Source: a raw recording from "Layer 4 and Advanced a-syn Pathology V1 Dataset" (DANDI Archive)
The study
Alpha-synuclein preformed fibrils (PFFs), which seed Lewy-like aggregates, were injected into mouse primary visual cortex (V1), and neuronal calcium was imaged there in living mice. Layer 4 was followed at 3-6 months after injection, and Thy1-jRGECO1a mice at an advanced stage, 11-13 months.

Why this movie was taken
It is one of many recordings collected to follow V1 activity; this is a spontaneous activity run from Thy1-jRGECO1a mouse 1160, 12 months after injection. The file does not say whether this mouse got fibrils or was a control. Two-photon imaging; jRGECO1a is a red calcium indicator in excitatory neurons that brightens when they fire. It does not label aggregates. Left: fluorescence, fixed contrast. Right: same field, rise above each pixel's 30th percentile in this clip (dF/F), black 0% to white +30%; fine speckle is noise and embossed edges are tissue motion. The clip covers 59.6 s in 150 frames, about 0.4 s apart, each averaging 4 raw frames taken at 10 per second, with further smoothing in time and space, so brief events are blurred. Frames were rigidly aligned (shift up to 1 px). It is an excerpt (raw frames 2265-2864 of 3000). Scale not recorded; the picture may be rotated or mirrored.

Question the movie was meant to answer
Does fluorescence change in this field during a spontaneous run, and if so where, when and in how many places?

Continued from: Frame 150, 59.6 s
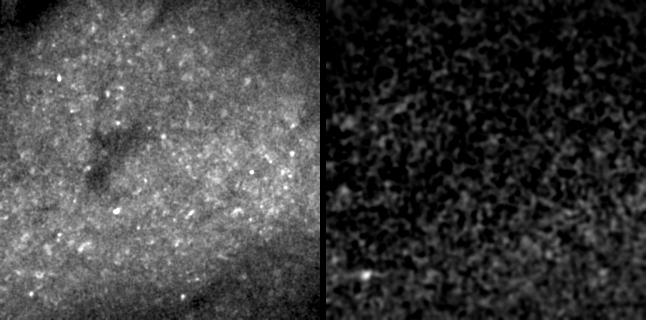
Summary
In this living visual cortex, excitatory neurons carry jRGECO1a: firing lets calcium in and brightens the indicator, then pumps and buffers clear the calcium. Over 59.6 s, activity appeared as scattered, brief local events on a fluctuating neuropil signal. Most strong events fill a compact rounded, triangular or crescent-shaped body around puncta that do not change, so they are probably somata, with a few likely dendrites. Small sets brightened together or in sequence around 6.8, 12-16, 25.2, 31.2-32.4 and 36.4-38 s, their members fading at different times, usually within one to three seconds. Strong individual sites stood out at 19.2, 22.0, 30.0, 41.6, 42.0, 46.8, 50.4 and 58.0 s. Many are the same cells firing again.

Neuropil rose and fell repeatedly, with the deepest troughs near 4.2, 10.4, 23.2, 40.4 and 52.8 s, 5-10% below the usual total fluorescence. Bright puncta did not dim with it and the vessel gap changed only in proportion, which argues against axial movement, blood absorption or lost light as the main cause. More local sites were also active when neuropil was high. Shared input to dendrites and axons is therefore the likelier explanation. Small tissue movements did occur, as around 8, 33 and 49-50 s. No frame tells us whether alpha-synuclein pathology is involved.

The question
Answered for this field. Fluorescence changes both locally and across the field. About fifty sites produced about eighty transients at least 20% above their surroundings (roughly 30-65 sites with stricter or looser limits; no equally large local dips). This is not a segmented cell count, and one cell may supply several sites. They lie throughout the field, with dense sets in the lower-left tissue and around the vessel gap. The fullest moment is 31.2-32.4 s, and the clearest single cells are at 6.8, 12.0, 19.2, 22.0, 30.0, 32.4, 36.8, 42.0, 46.8, 50.4 and 58.0 s. Field-wide changes are clear, and probably mainly neuropil calcium, though this needs a calcium-independent reference. Smoothing and noise prevent exact onsets or spike rates.

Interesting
1. The same cells fire repeatedly: about twenty sites recur. One above and left of the gap fires at 6.8, 19.2, 22.0 and 58.0 s; one at lowest left at 12.0, 16.4, 31.6 and probably 59.6 s. Neighbours also hand over activity, and part of the chain active at 25.2 s returns at 37.2 s. This could reflect local recurrent circuits. Confidence is high for recurrence, moderate for sequence, low for connectivity. Faster imaging over longer runs, testing whether groups recur above chance, would help.

2. Neuropil swings without the puncta, sometimes in bands that begin in upper or lower tissue. Another run from this mouse at 12 months shows the same independence. In other V1 work neuropil fluctuations are coherent over at least 200 µm and depend on brain state (PMC5519560). Confidence is moderate that calcium dominates, low on what drives it. Recording a calcium-independent fluorophore, pupil and locomotion together would test it.

3. Many bright puncta stay fixed with little calcium-like change; more than four fifths of those measured never rise 10% above their surroundings. jRGECO1a gathers in lysosomes in V1 neurons, where it responds less (PMC4846379), and age-related autofluorescence is the alternative (PMC10067636); they should not be read as aggregates. Confidence is high that most are inactive, low on identity. Spectral imaging, unlabelled age-matched mice and lysosomal and phospho-synuclein staining could distinguish these.

